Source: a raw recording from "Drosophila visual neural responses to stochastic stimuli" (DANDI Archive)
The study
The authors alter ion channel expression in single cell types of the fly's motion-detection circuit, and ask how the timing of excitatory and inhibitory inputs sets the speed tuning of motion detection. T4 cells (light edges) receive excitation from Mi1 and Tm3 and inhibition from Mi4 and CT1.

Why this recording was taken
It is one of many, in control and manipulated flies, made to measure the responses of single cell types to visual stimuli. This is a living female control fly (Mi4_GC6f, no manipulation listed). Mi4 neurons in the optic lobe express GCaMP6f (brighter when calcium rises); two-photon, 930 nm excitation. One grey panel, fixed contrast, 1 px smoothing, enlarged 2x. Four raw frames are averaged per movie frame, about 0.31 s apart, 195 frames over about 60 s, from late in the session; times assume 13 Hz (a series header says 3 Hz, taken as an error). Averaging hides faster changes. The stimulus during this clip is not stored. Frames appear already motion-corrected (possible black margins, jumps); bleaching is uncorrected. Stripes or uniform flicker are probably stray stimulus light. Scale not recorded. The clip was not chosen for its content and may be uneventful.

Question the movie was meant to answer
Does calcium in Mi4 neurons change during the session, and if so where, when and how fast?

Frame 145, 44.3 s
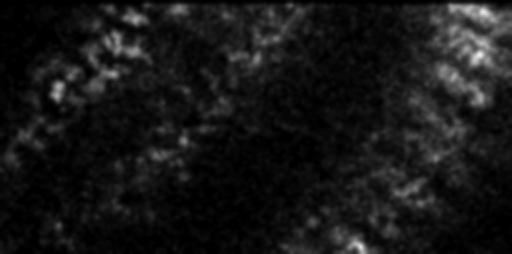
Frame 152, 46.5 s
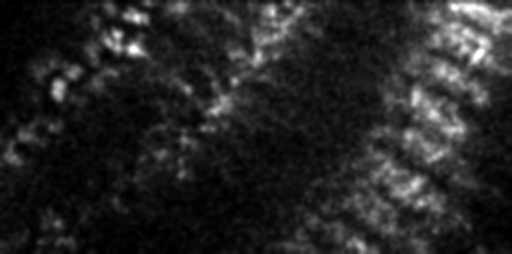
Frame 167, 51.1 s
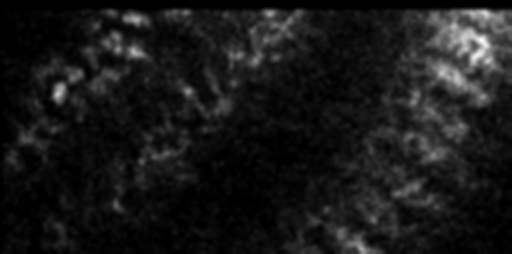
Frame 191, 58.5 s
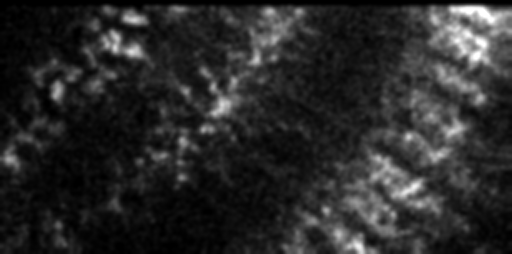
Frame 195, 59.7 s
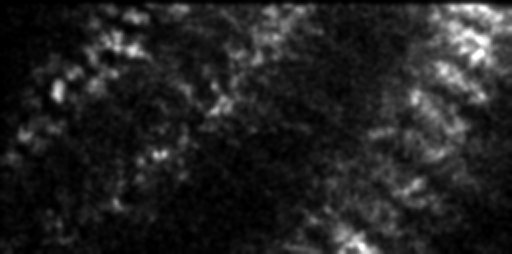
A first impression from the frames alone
Calcium waves cross the Mi4 column array in both directions, and the order between layers reverses with them. Seen: neighbouring broad-band columns brighten in turn from the middle to the near end (about 39.1 to 39.7 s), then from the near end toward the far end twice (about 45.5 to 46.8 s and 57.8 to 58.8 s). Outlines are mostly kept and there is no matching tissue shift. The cluster and thin band lag in the first wave and lead in the other two. Known: Mi4 is columnar and retinotopic and responds to light increments. Inference: a feature crosses the visual field and the oblique plane cuts different columns in each layer. A fixed delay between layers or lateral spread through the tissue fits the reversal less well. The stimulus is not stored, so spontaneous or network-propagated activity is not strictly excluded.

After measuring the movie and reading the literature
Calcium sweeps both ways across fly visual columns
In one fly, calcium swept column by column across its visual Mi4 cells three times in 22 seconds, once one way and twice the other, and the order between layers flipped with the direction, as a bright object crossing the fly's view would do, although what the fly saw is not known.

Mi4 is a columnar inhibitory neuron of the fly medulla with arbors in several layers. What the fly saw is not stored and no dark clip exists here, so the cause below is inferred.

Seen: in the stable part of this one recording, 3 of 3 reported sweeps are present. Broad-band columns rise in turn toward the near end at frames 127-130, and away from it at 149-152 and 189-192, at 0.11-0.13 s per column. They pass a slope scan, narrowly against the stricter null (0.55-0.59 vs 0.53).

The layers flip with direction. By half-rise, thin-band middle and near-end terminal lag the near broad band in the first sweep (0.39, 0.76 s) and lead in both others (0.43, 0.74; 0.28, 0.72 s): 3 of 3. By peak time the lead holds clearly in only 1 of 2 return sweeps, as the third event builds slowly in those layers. Onsets at 14 chosen sites mirror between sweeps 1 and 2 (r = -0.994), but the cluster contributes one edge terminal and some left-out bins misfit by 0.2-0.4 s.

A fixed delay cannot produce the sign change, though one of a few tenths of a second added to position is not excluded. A flat wave through the image fits the 14 sites (R2 0.92-0.94) and fails only with the weak near end of the thin band, which fires last despite lying between earlier sites (R2 0.13-0.15). A map-ordered sweep is therefore favoured, not proven.

Processing: a simulation of four-frame averaging gives half-rise errors of 0.033 s sd, 0.096 s range, against spans of 1.3-1.4 s. Averaging could thus blur lags near 0.1 s but not create the sweeps or reverse them. Motion correction was already applied; residual shifts are about 1 raw pixel, and z was not testable. The excerpt hides the stimulus and any earlier or later sweeps; frames 1-90 were too unsteady to count.

Likeliest reading (about 80%): a bright edge or bar crossed the visual field in opposite directions. Mi4 is ON-responding and columns are retinotopic. A spontaneous map-ordered wave would look alike. Sweeps above the shift null occurred in 0 of 5 other clips, probably under other stimuli.

Nearest opened paper: PMC3466426, oppositely tilted medulla activation to moving bars in blowfly. Only the Mi4, three-layer case is left as new. The source paper could not be opened.

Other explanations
1. Spontaneous or network wave in retinotopic coordinates, about 9%. It predicts the same order, so timing cannot exclude it. Against: visual session, similar speed both ways, 0 of 5 other clips (weak).
2. Lateral spread or planar wave through the tissue by image position, about 5%. My first version dismissed this too strongly: it fits the 14 core sites (R2 0.92-0.94, r with distance from terminal 0.95-0.96). With near-thin bins R2 is 0.13-0.15; weak bins, wide bootstrap errors in e2 (0.2-0.9 frame).
3. Fixed layer delay as the whole cause of the order, about 3%: needs one sign, but half-rise sign flips in 3 of 3 sweeps. A smaller fixed delay added to position is not excluded: half-rise midpoints give -0.02 to +0.19 s, but peaks give up to +0.09 s (e1/e2) and +0.39 s (e1/e3), and with free speed the residual reaches 0.15-0.36 s (half-rise) or 0.40-0.79 s (peak), mostly positive. So "no delay" is not shown.
4. Focus or motion, about 2%: shifts about 1 raw px; a rigid z change would not travel both ways. Not tested in raw frames.
5. Stray stimulus light, under 1%: signal confined to neurites.

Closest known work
PMC3466426 (opened) is nearest: in blowfly distal medulla, calcium activation moved consecutively with a moving bar or edge, and row-time plots tilted in opposite senses for up and down. Same: bidirectional sweep in a retinotopic medulla population. Differs: Calliphora, dye-filled mixed and tangential cells, known stimulus. Left as new: the sweep in genetically labelled Mi4, with three layers timed together, in one fly with unknown stimulus.
PMC8891015 (opened): Mi4 is ON, with local receptive fields; single-cell patch, no population sweep.
PMC7069908 (opened): review; Mi4 low-pass, CT1 terminals retinotopic.
PMC5582866 (opened): retinotopic columns, Mi4 as T4 input.
PMC8371135 (opened): bar mapping of Tm9, not Mi4.
PMC13211874 (opened): C2/C3 feedback; no such sweep in passages read.

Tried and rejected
Frames 1-90: displaced, correlation down to 0.4, not judged. Simultaneous rises near frames 86, 108 and 118-119: not oblique. Most cluster bins and thin bins 0-3, 8-11: weak or without a clean e1 rise; this makes the 14-site set a post hoc choice. The claim of zero layer delay was dropped after free-speed and peak-time checks. Nominal p values in a check not used, since neighbouring bins are correlated. Possible sweep in other4 near frames 76-78 and 103: not supported (0.03). Checks gave no usable output and were replaced by a check.

